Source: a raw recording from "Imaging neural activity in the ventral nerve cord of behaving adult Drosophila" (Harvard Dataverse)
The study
The authors open the dorsal thorax of adult flies to image nerve cord and neck-connective neurons by two-photon microscopy while the tethered fly moves its legs on an air-supported ball.

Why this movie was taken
It is one whole trial of many, collected to learn when Moonwalker Ascending Neurons (MANs), which project from nerve cord to brain, are active. Earlier work had activated them artificially; their natural activity was unknown. Left: x-z cross-section of the neck connective in an adult female (MAN > GCaMP6s; tdTomato). The line labels a dorsal and a ventral pair; spots are not individually identified and may include other axons. Cyan is GCaMP6s (calcium; decays over about 1 s), red is tdTomato (activity-independent), white both. Changes shared by both colours suggest tissue motion, which is not corrected. 0.104 µm/px horizontally; vertical is depth, scale unknown. Each frame averages 2 scans, smoothed, fixed contrast. Right: infrared side view, one snapshot per frame, so steps and walking direction are not resolved; yellow is a computed motion tint; black means no video. 300 frames, 0.727 s apart, 0-217.3 s. Behaviour is spontaneous except for air puffs at 194.3, 195.9 and 197.6 s.

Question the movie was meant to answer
Does calcium in the labelled axons change during the trial, in which ones, and is any change related to the fly's movements or the puffs?

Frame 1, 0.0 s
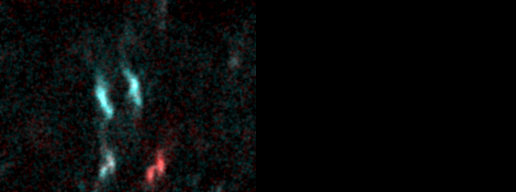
The neck connective is the cable of axons joining the fly's nerve cord to its brain, and here a few labelled fibres are cut in cross-section as they run through it. Moonwalker Ascending Neurons carry signals from the nerve cord up to the brain; artificially activating them has been linked to behavioural persistence [PMC10076225], but when they fire naturally was unknown. When an axon fires, calcium enters through voltage-gated channels and GCaMP6s brightens, then fades over about a second, while tdTomato should stay constant unless the tissue moves. The trial asks whether calcium rises with spontaneous movement or with the late air puffs, which should excite mechanosensory pathways.

At the start, four main profiles stand out: an upper pair dominated by GCaMP6s, and a deeper pair in which one member carries both proteins and the other mostly tdTomato. These are probably the dorsal and ventral pairs, although other axons may contribute, and the profiles' stretch along depth partly reflects poorer axial resolution. The upper pair may hold raised calcium, or may simply express more GCaMP6s relative to tdTomato; one frame cannot separate these, so it serves only as a starting reference. The fly's behaviour is unknown, because no video accompanies this moment.

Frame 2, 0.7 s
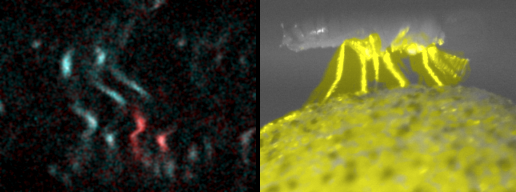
The fly is probably already active, and its movement is shifting the connective enough to mask any modest calcium change. The legs stand on the ball, and the motion tint covers both legs and ball while sparing most of the body, which suggests stepping or pushing, though direction is unresolved. The labelled axons shift and kink together, those rich in GCaMP6s and those rich in tdTomato alike. Leg and body muscles probably tug on the nerve cord and neck as they contract.

The extra profiles are probably the same axons caught at two positions, since two scans are averaged: the GCaMP6s-rich pair and the deeper pair each appear roughly doubled. That splitting would also dim the upper pair, so its fainter GCaMP6s is not evidence that firing fell. The deeper tdTomato-rich axon keeps its colour balance, so no calcium rise shows there. The kinks suggest motion also shaped the profiles I attributed partly to axial resolution.

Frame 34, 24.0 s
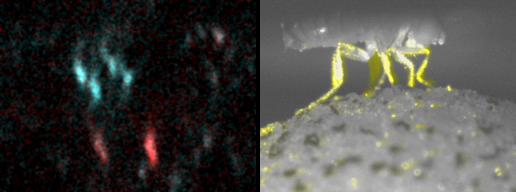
Calcium in the upper, probably dorsal, pair falls and then jumps back up, and both members change together, which suggests shared input or coupling. GCaMP6s dominates them early and gives way between about 12 and 16 s, until tdTomato predominates at 16.0 s. The pair partly recovers to 20.3 s, slips back to balance by 22.5 s, then refills within about 1.5 s and is strong at 24.0 s. Motion should affect both proteins, so this shift in balance points to calcium; unequal expression alone, which I left open at the start, cannot explain it.

Stepping alone does not set this signal. The fly keeps its legs and ball moving almost without pause until 23.3 s, while the pair's calcium goes from high to low to high. The final rise begins in the last second or so of that bout and is complete at 24.0 s, when the ball has just become nearly still. Perhaps slowing, stopping, or an unresolved action accompanying it drives the neurons, but one pairing cannot establish that.

The deeper GCaMP6s-carrying axon is GCaMP6s-rich early but tdTomato-dominated at 24.0 s, so it probably follows different input. Its neighbour stays tdTomato-dominated, showing no clear calcium rise.

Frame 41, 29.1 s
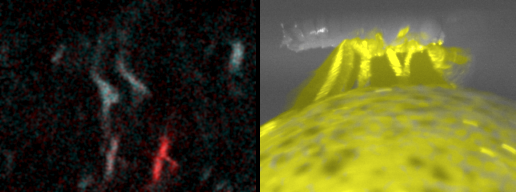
The dorsal pair's calcium drains away together during a pause of about three seconds, while the deeper GCaMP6s-carrying axon does the opposite as movement returns. GCaMP6s stays dominant in the pair just after the ball stops, is already weakening by 26.2 s while the fly is mostly still, and approaches balance with tdTomato by 26.9-27.6 s, as the legs and ball begin to move again. Most of the decline therefore belongs to the rest, not to the new walking, after which the pair only hovers near balance. It outlasts a simple one-second indicator decay, so firing probably tapers. A signal that is high around the stop and fades during rest could mark the transition or simply outlast the walking; one bout cannot separate these.

The deeper axon is tdTomato-dominated at rest, then gains GCaMP6s by 26.9-27.6 s and stays near balance as movement intensifies. Its gain appears about one sampling interval before the legs visibly move, close to the limit of synchrony, so it could carry a motor command as well as leg sensory feedback. Its tdTomato-rich neighbour also shifts and splits but keeps its balance, so motion alone is an unlikely explanation.

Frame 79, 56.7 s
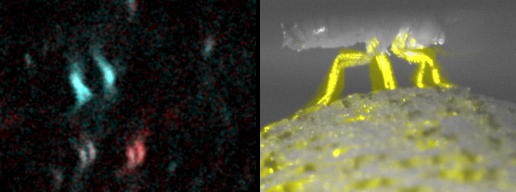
The dorsal pair drops to low calcium during vigorous movement, then refills while the fly is still moving, so my idea that its signal marks stopping now looks too narrow. tdTomato predominates in both members from about 30.5 to 34.2 s. GCaMP6s then returns within about 1.5 s, dominating by 35.6 s as ball motion weakens and remaining strong at 38.5 s with legs and ball in full motion again. The pair dips toward balance at 49.4 s, is high as the ball stops at 50.9 s, and is strong at 56.7 s, when the legs move over a ball that barely turns. The pair may follow a particular kind of movement, such as a change of direction or posture, that single snapshots cannot identify.

The deeper GCaMP6s-carrying axon better fits leg activity: it nears balance at 42.9 and 47.2 s, turns tdTomato-dominated at rest, and regains balance as the legs move again. It was pinker earlier in the same movement, however, so the coupling is loose. The axons also split widely at 52.3 s while the legs and ball are still. What moves then is probably the proboscis, extending beneath the head between the forelegs, so feeding or neck muscles may be what shifts the connective.

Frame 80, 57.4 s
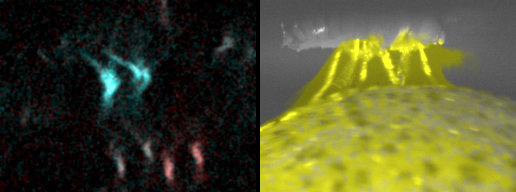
The fly bursts into vigorous leg movement, and within one sampling interval the dorsal pair stays rich in calcium. At 56.7 s the legs moved over a ball that barely turned; now the motion tint covers the whole leg span and most of the ball. GCaMP6s still dominates both dorsal axons, so their calcium was already high before this burst. Because the indicator decays over about a second, this could be continued firing or signal left from earlier, and the next few seconds should tell.

The deeper GCaMP6s-carrying axon stays near balance, with no clear extra gain despite the stronger movement. Its link to leg activity therefore does not look simply graded, though its response may lag.

The burst also jerks the connective sideways. Each deeper axon now appears at two well-separated positions with its own protein balance kept, while the dorsal pair bends and smears. Its apparent left-right difference in brightness is therefore unreliable.

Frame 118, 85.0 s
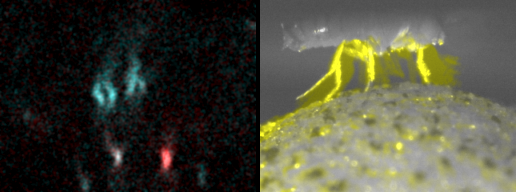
The deeper GCaMP6s-carrying axon appears tied to walking rather than to leg movement in general. It becomes GCaMP6s-rich by 61.8 s, when legs and ball move vigorously, and peaks at 62.5-65.4 s, holding on as the ball slows and briefly stops. It turns tdTomato-dominated from 71.2 to 77.0 s, when mainly the forelegs move, held forward past the head in probable grooming, over a nearly still ball. It starts to recover at 77.8-78.5 s, just before the ball turns again at 79.2 s, and is near balance at 80.7 and 85.0 s. An early rise would fit a motor command or preparation. Its neighbour stays tdTomato-dominated throughout, so motion alone does not explain this.

The dorsal pair again changes together, but on its own schedule. Its calcium falls to near balance by 61.8 s, then rises by 64.0-64.7 s as the ball slows to a brief stop. It is still high when the ball stops again at 70.5 s, then drains steadily and stays low from about 74 s. The forelegs keep moving through most of that decline, so foreleg movement alone does not sustain the signal. After walking restarts at 79.2 s the pair stays tdTomato-rich for about three seconds, then refills by 83-85 s. It therefore appears to lag the fly's walking on both sides, emptying some seconds after it ends and refilling some seconds after it begins.

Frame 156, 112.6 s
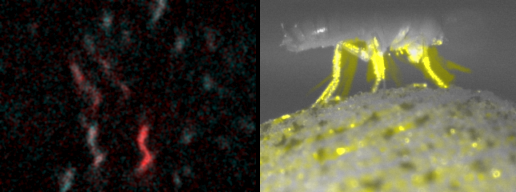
The dorsal pair's calcium again switches in both members together, and its lows follow pauses in walking with a delay of several seconds. GCaMP6s dominates the pair through vigorous leg and ball movement at 89.4 s. The ball stops at 90.1 s, and calcium drains over about five seconds, so tdTomato predominates by 94.5 s. Walking resumes near 96 s and the pair is GCaMP6s-rich within about three seconds, staying so through 103.2 s. It is still high at 108.3 s, when the ball has just stopped and only the forelegs move, lifted before the head in probable grooming. By 111-112 s it has emptied again, so the low at 112.6 s catches the first moment of new stepping, before any refill. Time since walking ended also explains why similar foreleg movement at 75.6 s accompanied low calcium. The drain is slower than a one-second indicator decay, so firing probably tapers. Lows seen earlier during continuous walking still mean that walking alone is not enough.

The deeper GCaMP6s-carrying axon follows walking better: it is tdTomato-dominated in stillness, only partly recovers with slight leg movement at 98.8 s, and is GCaMP6s-rich at 103.2 s. Its near balance at 108.3 s is probably calcium left from steps just ended, because it continues to fall through the foreleg movement. Its neighbour also pales slightly at 103.2 s, perhaps a weaker calcium gain.

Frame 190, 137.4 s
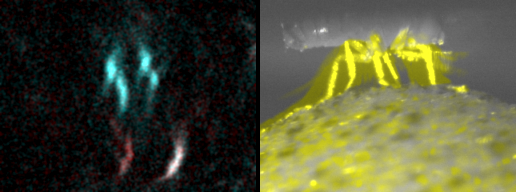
The deeper axon I had called steadily tdTomato-dominated also carries a calcium signal, which corrects my earlier reading. It is strongly tdTomato-rich at 112.6 s, near balance at 117.0 s, tdTomato-dominated again through 125.0 and 129.4 s, then balanced at 137.4 s. Shared tissue motion should not change that balance.

Its partner can go the opposite way. It is GCaMP6s-rich at 117.0 and 120.6 s, yet tdTomato-dominated at 137.4 s while legs and ball move. This weakens its link to walking; the two deeper axons may follow side-specific actions such as turning, but that is a guess.

The dorsal pair still rises and falls together, again lagging the fly's movement: high at 117.0 and 120.6 s, draining while the fly stands almost motionless at 122-124 s, low at 125.0 s. Walking resumes in earnest at 127.9 s, yet the pair stays tdTomato-dominated through the strong ball motion at 129.4 s and refills only at 131.5-132.3 s. Its calcium therefore does not scale with ball movement from moment to moment. The deeper neighbour's gains at 117.0 and 137.4 s come when the pair is high, perhaps reflecting partly shared input.

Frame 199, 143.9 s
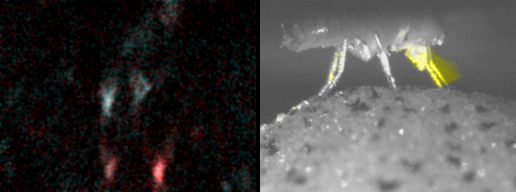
Within one walking bout the two deeper axons trade calcium, then both lose it as the fly stops walking. The axon nearly balanced at 137.4 s slides to tdTomato dominance by 141.0 s, while its partner gains GCaMP6s, clearly by 139.5 s, and holds it through 141.7 s. Opposite shifts in axons that move together cannot be shared tissue motion. Each is probably recruited by a particular phase of walking, perhaps turning, though direction is unresolved.

The dorsal pair stays GCaMP6s-rich through walking and past the stop: the ball is nearly still at 141.7 s and only the forelegs move much, probably grooming, yet calcium is still high at 142.4 s. By 143.9 s both members are near balance. That fall fits indicator decay after firing ends, so firing probably continued briefly into the foreleg movement. High calcium early and low calcium later may explain why probable grooming accompanied both states before, but the trigger for switching off remains unknown.

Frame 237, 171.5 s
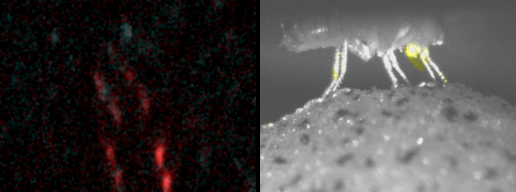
The dorsal pair repeats its last cycle: calcium refills with walking, outlasts the walk, then empties during rest. Walking resumes at 144.6 s and GCaMP6s dominates both members by about 146 s, remaining so at 148.3 and 153.3 s, when all the legs and the ball move vigorously. The ball stops at 156.3 s, and the pair is still high at 157.7 s, when mainly the forelegs move. It then drains to tdTomato dominance by 160-162 s. Most of that fall happens with all the legs planted, before the forelegs lift again at 161.3 s in probable grooming, so the drain follows the end of walking rather than foreleg work. The pair stays low through 171.5 s. Earlier lows during walking still rule out a simple walking signal.

The deeper GCaMP6s-carrying axon is below or near balance during walking, then tdTomato-dominated from 161.3 s, again fitting recruitment by walking. Its neighbour also nears balance at 154.8-156.3 s, late in the walk, before returning to strong tdTomato dominance.

From about 164 s the resting fly is not motionless: what is probably its proboscis extends and retracts again and again beneath the head. The axons keep jumping and splitting, as at 167.2 s, with the legs still, so proboscis or swallowing movements probably pull on the connective. They restore GCaMP6s in neither pair, so proboscis movement alone does not drive these axons.

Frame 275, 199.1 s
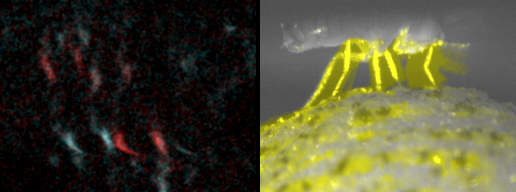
The deeper GCaMP6s-carrying axon fires around the air puffs while the fly is standing, and the dorsal pair stays quiet. The axon is tdTomato-dominated through 194.0 s, near balance at 194.8 s, just after the first puff, and strongly GCaMP6s-rich from 195.5 to 197.7 s, across the second and third puffs. All the legs are planted and the ball is still during that plateau; walking starts only at 198.4 s. Its neighbour moves with it but stays tdTomato-dominated, so this one-sided gain is calcium, not motion, and walking cannot be its cause. Mechanosensory input from the puffs is the likeliest driver. The hindlegs also return to the ball at 194.0-194.8 s, and the axon could be preparing the walk that follows, so one series of puffs does not settle it.

The dorsal pair remains tdTomato-dominated through all three puffs, with slight paling at 199.1 s as the fly moves off. The puffs therefore do not drive it directly.

From about 177 to 194 s the fly lifts both hindlegs behind it, probably rubbing them or grooming the abdomen, and puts them down around the first puff. The dorsal pair pales modestly at 177-182 s, as this bout begins, without reaching balance, then fades although the hindlegs keep working. The probable proboscis also keeps extending through this period.

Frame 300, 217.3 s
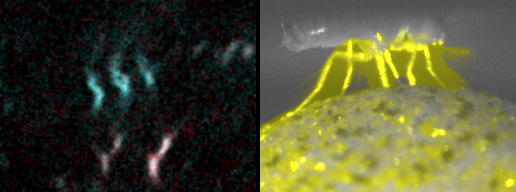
The dorsal pair switches to sustained high calcium once the fly walks off, both members together. The pair passes balance at 199.9 s and is clearly GCaMP6s-rich by 200.6 s, about two seconds after walking began and three seconds after the last puff. It stays high while the ball pauses and the forelegs lift at 200.6-201.3 s, dips slightly at 202.0 s, and is strong from 203.5 s through vigorous leg and ball movement to 217.3 s. That far outlasts indicator decay, so firing probably continues. The pair was quiet through all three puffs and rose only after movement began, with the same kind of lag seen after earlier restarts. A delayed response to walking therefore explains the rise better than a direct sensory response; a slower puff-triggered state remains possible.

The tdTomato-rich deeper axon follows later, staying low through 204.9 s and then gaining GCaMP6s to near balance by 206.4 s. It again gains while the dorsal pair is high, but with a lag, so any shared input is partial. Its partner is GCaMP6s-rich at 207.9 s, pinker at 211.5 s, recovers around 213-214 s and is pinker again by 215-217 s despite continued movement, so walking alone does not set its calcium.

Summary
The labelled axons run through the neck connective; firing admits calcium, raising GCaMP6s relative to tdTomato. The dorsal pair switches together between high and low calcium over seconds to tens of seconds. It is high at 0.0 s, low at 16.0 s while the fly walks, high again at 24.0 s, and low at 31-34 s during vigorous walking. From then on it mostly follows locomotion with a delay of about 2-4 s. It drains within about five seconds of each long stop (70.5, 90.1, 107.6, 121.4, 156.3 s) and refills one to four seconds after walking restarts. It stays low in rest, foreleg grooming, proboscis extension and hindleg grooming from about 161 s, apart from modest paling at 177-182 s. It rises again at 199.9-200.6 s and remains high to 217.3 s, longer than indicator decay, so firing probably continues.

The deeper axons behave partly separately. One often gains calcium with walking, as at 61.8 and 103.2 s, and also around the puffs. Its tdTomato-rich neighbour gains at 117.0, 137.4, 154.8 and after 206 s. Both proteins shift and split together as tissue moves.

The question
Yes, with limits. Calcium clearly changes in both dorsal axons and, partly independently, in both deeper axons, because the protein balance changes while tissue motion is shared. The dorsal pair is related to movement: its calcium tracks ball motion with a lag of a few seconds far better than chance, and it never stays high through a long stop. Yet it can be low during continuous walking (16.0, 33.4 s), so walking is not sufficient. Other work found that these neurons encode ball pushing and backward walking more than forward walking [PMC10076225], which could explain the gaps, but direction is unresolved here. The deeper GCaMP6s-carrying axon also follows walking, with exceptions at 137.4 and 217.3 s. It responds around the puffs: it rises at 194.8 s and stays high to 197.7 s while the legs and ball are still. The dorsal pair does not respond during the puffs; it rises only after walking begins at 198.4 s. The profiles are not proven to be MANs.

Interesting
First, the dorsal pair outlasts each walk by seconds and refills late. It may carry a slow locomotor or behavioural-persistence state. Confidence in the lagged relation is fairly high, in the meaning low. Aligning many trials to starts and stops, with ball velocity resolved into forward, backward and pushing, would test it.

Second, one deeper axon, not its partner, fires across the puffs in a standing fly. It may carry touch or wind input, or prepare walking; the hindlegs were also being lowered at the first puff. The calcium rise is clear, its cause moderately likely. Repeated puffs to resting flies, separating those followed by walking from those not, would discriminate. The two deeper axons also trade calcium within one walk (137.4-141.0 s), perhaps signalling turns.

Third, the connective jumps by up to about 3 µm while the legs are still. What is probably the proboscis extends repeatedly then (52.3 s, and from about 164 s), and in the snapshots both show the same apparent cycle of about two seconds. Proboscis or swallowing muscles probably pull on it, though slow sampling may hide the true rhythm. Immobilising the proboscis, with faster filming, would test this.

